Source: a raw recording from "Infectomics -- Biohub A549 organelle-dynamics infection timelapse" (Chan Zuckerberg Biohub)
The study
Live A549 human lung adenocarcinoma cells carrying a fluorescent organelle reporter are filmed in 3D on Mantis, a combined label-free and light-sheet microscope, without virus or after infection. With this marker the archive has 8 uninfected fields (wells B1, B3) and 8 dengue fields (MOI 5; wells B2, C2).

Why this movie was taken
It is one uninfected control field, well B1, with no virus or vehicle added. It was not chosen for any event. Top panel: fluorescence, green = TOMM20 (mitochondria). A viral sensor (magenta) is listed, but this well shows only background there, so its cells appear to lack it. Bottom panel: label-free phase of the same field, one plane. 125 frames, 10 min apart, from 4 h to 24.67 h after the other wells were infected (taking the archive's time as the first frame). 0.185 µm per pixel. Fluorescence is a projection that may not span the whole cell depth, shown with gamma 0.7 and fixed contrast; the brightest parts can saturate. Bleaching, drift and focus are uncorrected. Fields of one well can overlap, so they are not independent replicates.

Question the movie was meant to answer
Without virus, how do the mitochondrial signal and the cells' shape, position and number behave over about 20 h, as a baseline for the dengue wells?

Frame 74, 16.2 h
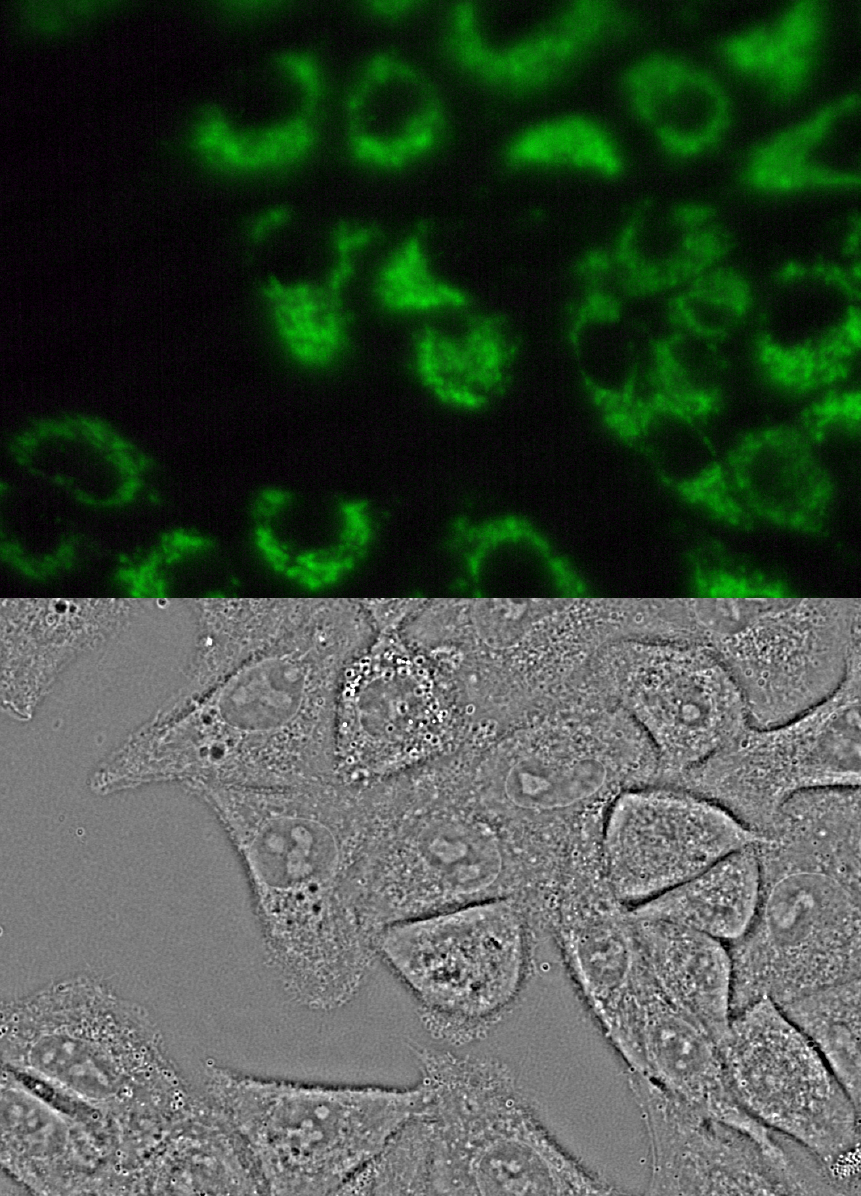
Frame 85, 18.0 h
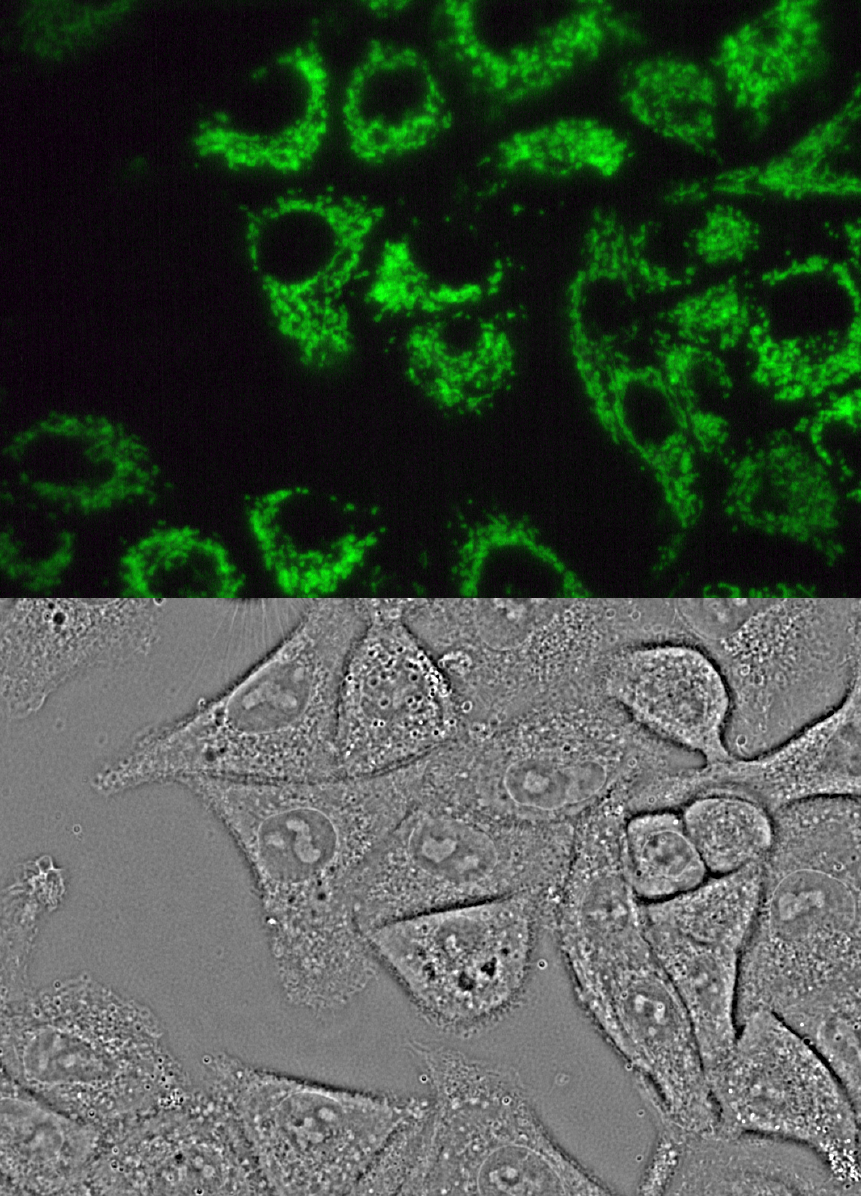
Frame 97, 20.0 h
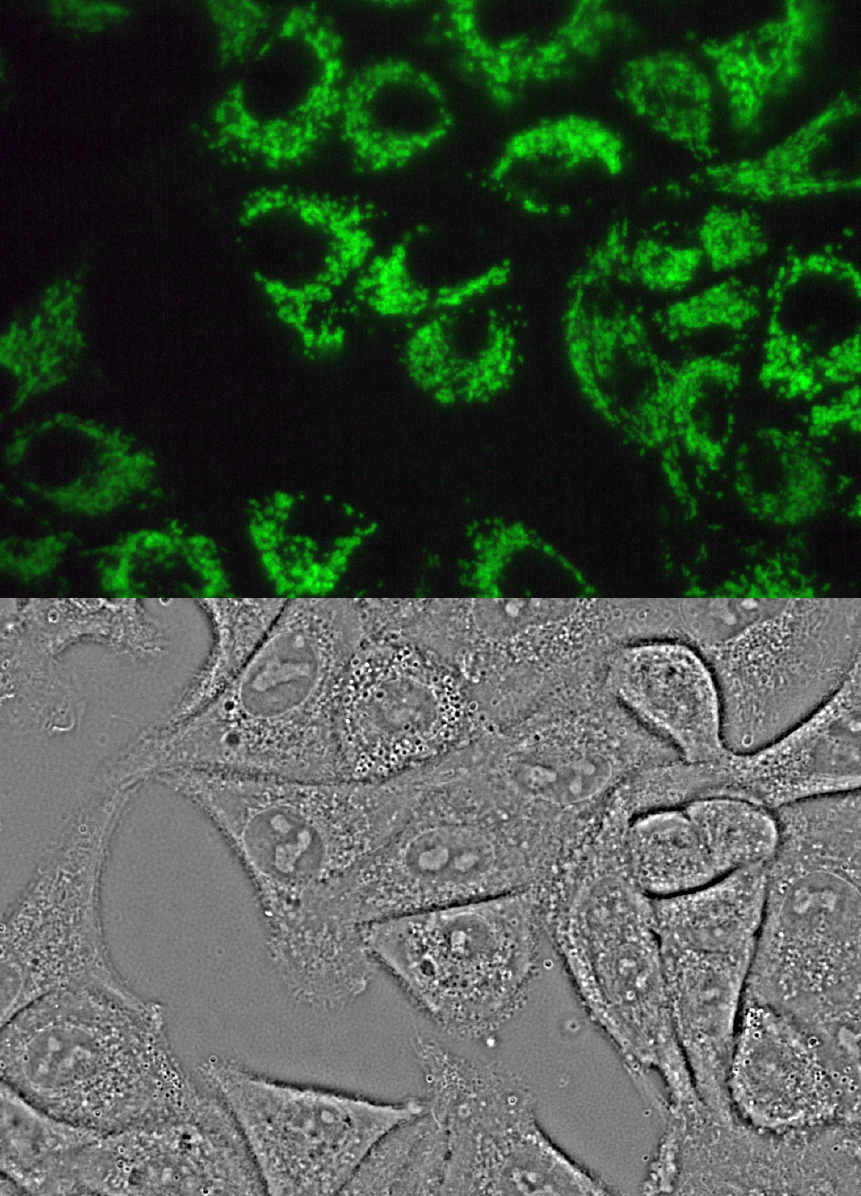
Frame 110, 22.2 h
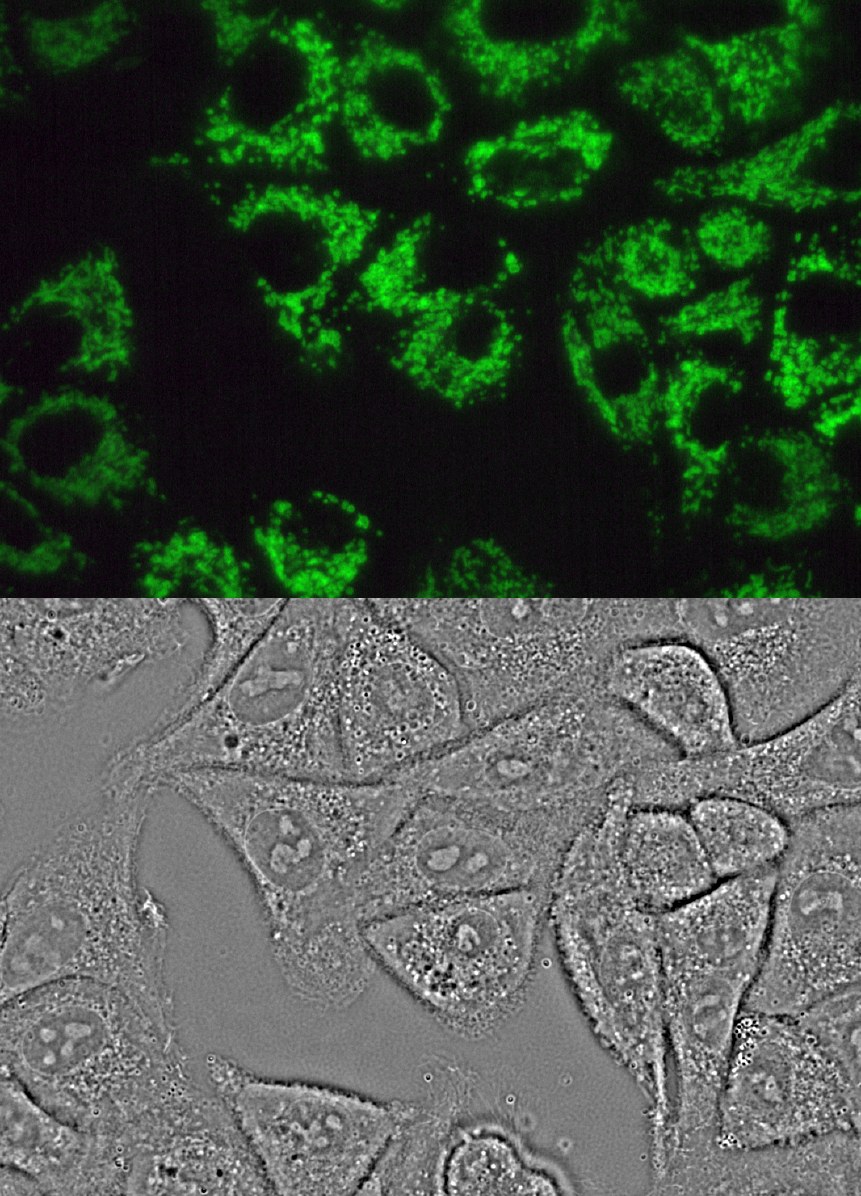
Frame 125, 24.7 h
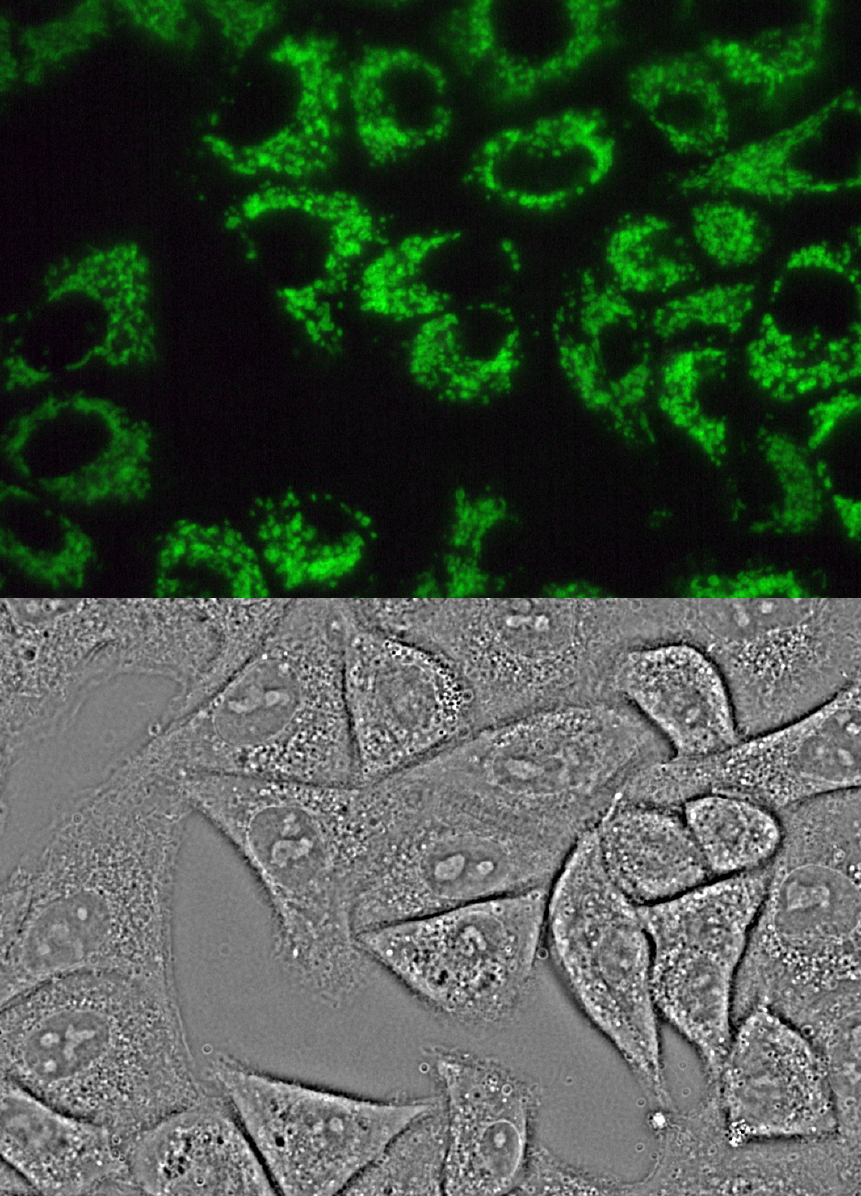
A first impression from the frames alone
Mitochondria become granular at different rates in different cells, and the brighter TOMM20 cells seem to change first. Frames: by about 17.5 to 20.5 h the bright central daughters, the thick cell beneath them and the lower-edge cell carry mostly round pieces. The dimmer slender cell still holds long parallel threads until about 20.5 h, and the dim cell entering from the left still looked threaded near 22 h. The notes report the granular drift as a field average and do not explain this spread between cells. Inference: if the drift scales with reporter level, the cause could be TOMM20 overexpression or fluorophore-driven light damage. Crowding or nutrient loss should act on dim and bright cells alike. Cell elongation is a confounder, because a stretched cell aligns its threads along microtubules. Saturation in bright cells could also hide threads.

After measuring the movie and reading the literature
No sign brightness speeds mitochondrial fragmentation
In five uninfected fields from two wells mitochondria drifted from threads towards round grains over about 20 hours, but we found no sign that brightly labelled cells change faster than dim ones, although a difference of up to about twofold could have been missed.

Against or missing first. There is no unilluminated control, elongation and time since division were not regressed, and the interaction test was not calibrated with an injected effect. Its interval still allows the brightest patches to change about twice as fast as the dimmest. The claim kept is therefore narrow: no sign of a brightness-dependent rate in 0 of 5 uninfected fields, from two wells.

The reader saw mitochondria turn granular at different speeds and thought the brighter TOMM20 cells went first. The drift is real. Threads seen at 5-10 h give way to discrete round bodies, many ring-like, by 22-25 h. Structure-tensor coherence falls in 5 of 5 uninfected fields, and late tiles scored blind were more granular than early ones. Cells do differ. In the main movie the thick and lower-edge cells were low by frames 60-78; the slender cell reached 0.318 only at frame 125, unevenly. But a third bright cell fell later, and one of the dim cells was already as low as the bright ones. Six boxed cells cannot show an order.

Across fields, dim, middle and bright thirds all fall (0.419 to 0.368, 0.380 to 0.337, 0.352 to 0.311). The brightness-by-time interaction is +0.009 [-0.024, 0.029], against a time effect of -0.029. In 155 tracked patches early brightness does not predict slope (rho -0.03). Some single-field results lean the reader's way without significance, and the main movie alone leans the opposite way.

Bright patches measure less thread-like already in frames 1-25, so a reader watching only the later half could take a standing difference for one in timing. How far that difference is biological is untested. The projection could produce part of it: superposing two threaded layers lowers coherence from 0.424 to 0.381, and brightness alone does not, but adding a blurred layer had no effect. Early blind scores did not show the offset (rho -0.05, n=16), and in one field it disappears with sharpness and contrast as covariates. That bright cells are thicker is inference. Gamma and size reduction were common to all movies; saturation covers at most 2% of the boxed cells.

Cause is untested. Every field was illuminated, so a uniform light effect cannot be told from medium ageing, and projected brightness is an imperfect proxy for reporter level. No paper accompanies the record, and none was found. The nearest paper opened, PMC11567556, treats phototoxicity through excited fluorophores in enteroids by RNA. Nothing new is claimed: ordinary drift, variety between cells, and no support for brightness setting the rate.

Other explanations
Reporter level sets the rate, through TOMM20 overexpression or fluorophore light damage (about 15%). For: two bright cells are granular early and the dim left cell keeps its C; field_B_1_000000 tracks lean this way (sharpness-adjusted rho -0.30, p=0.14), as do slopes adjusted for starting C there (-0.28, p=0.17), in field_B_3_000001 (-0.34, p=0.11) and pooled (-0.10, p=0.2), none significant; covariate-adjusted interactions are negative in 3 of 5 fields, all intervals spanning zero. Against: no pooled interaction, track or blind-score relation. Up to about twofold is not excluded.

Uniform stress (light dose or medium ageing): compatible with the drift; cannot be separated here.

Cell shape as the main cause of the slender cell's lag (about 20%). For: C falls late as it shortens. Against: 0.342 at f60 while elongated, in a box that includes neighbours. Not regressed.

Time since division: not tested; the thick cell was granular by f60-78 with no division noticed.

Saturation or noise: unlikely (0-2% saturated; noise matching leaves the offset). Focus varies; sharpness covariates leave the drift.

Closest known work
Nearest opened: PMC11567556 (passages read): states that phototoxicity comes from ROS generated by exciting fluorescent molecules, with mitochondrial depolarisation, and finds mitochondrial-gene changes at low light dose. Same: the light-damage idea. Differs: intestinal enteroids and RNA, not mitochondrial shape against reporter level. Nothing is left here to claim as new.
PMC9707766 (passages read): overexpressed mCherry-TOM20-N and its mislocalisation with ATP13A2; no expression-dependent fragmentation in the passages read.
PMC13762018 (one passage read; abstract): TOMM20 abundance and mitochondrial size in prolonged HEK293 culture, dependent on medium replacement. Differs: other cells, no single-cell time course in what was read.
PMC8161535 (abstract only): mitochondria are very vulnerable to photodamage.
PMC12162348 (abstract only): fragmented and donut-shaped mitochondria after galectin-8.
PMC3260148 (abstract only): high-content measurement of mitochondrial morphology in MCF-7 cells.
None of the passages or abstracts read plots fragmentation rate against reporter brightness.

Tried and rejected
Hessian eigenvalue blobness: tracked focus and did not separate hand-labelled crops. Watershed cell segmentation: merged crowded cells; replaced by 26-px-radius patches and tracks, so many cells give several patches, and tracks start at different times. Coherence kept: threaded crops 0.33-0.56, granular 0.29-0.32; agreed with blind scores (rho -0.56); weak on dim, blurred cells, and mixes thread alignment with length. Blind scoring was by one reader who had already seen the movies; 7 of 60 tiles unscorable; p values are per tile. In main alone the sharpness-adjusted slope gave rho +0.41, p=0.03 (dim faster, opposite to the claim); not seen in the pooled set, not believed. In the single dengue field, late coherence is not lower than in uninfected fields; one field, not pursued.

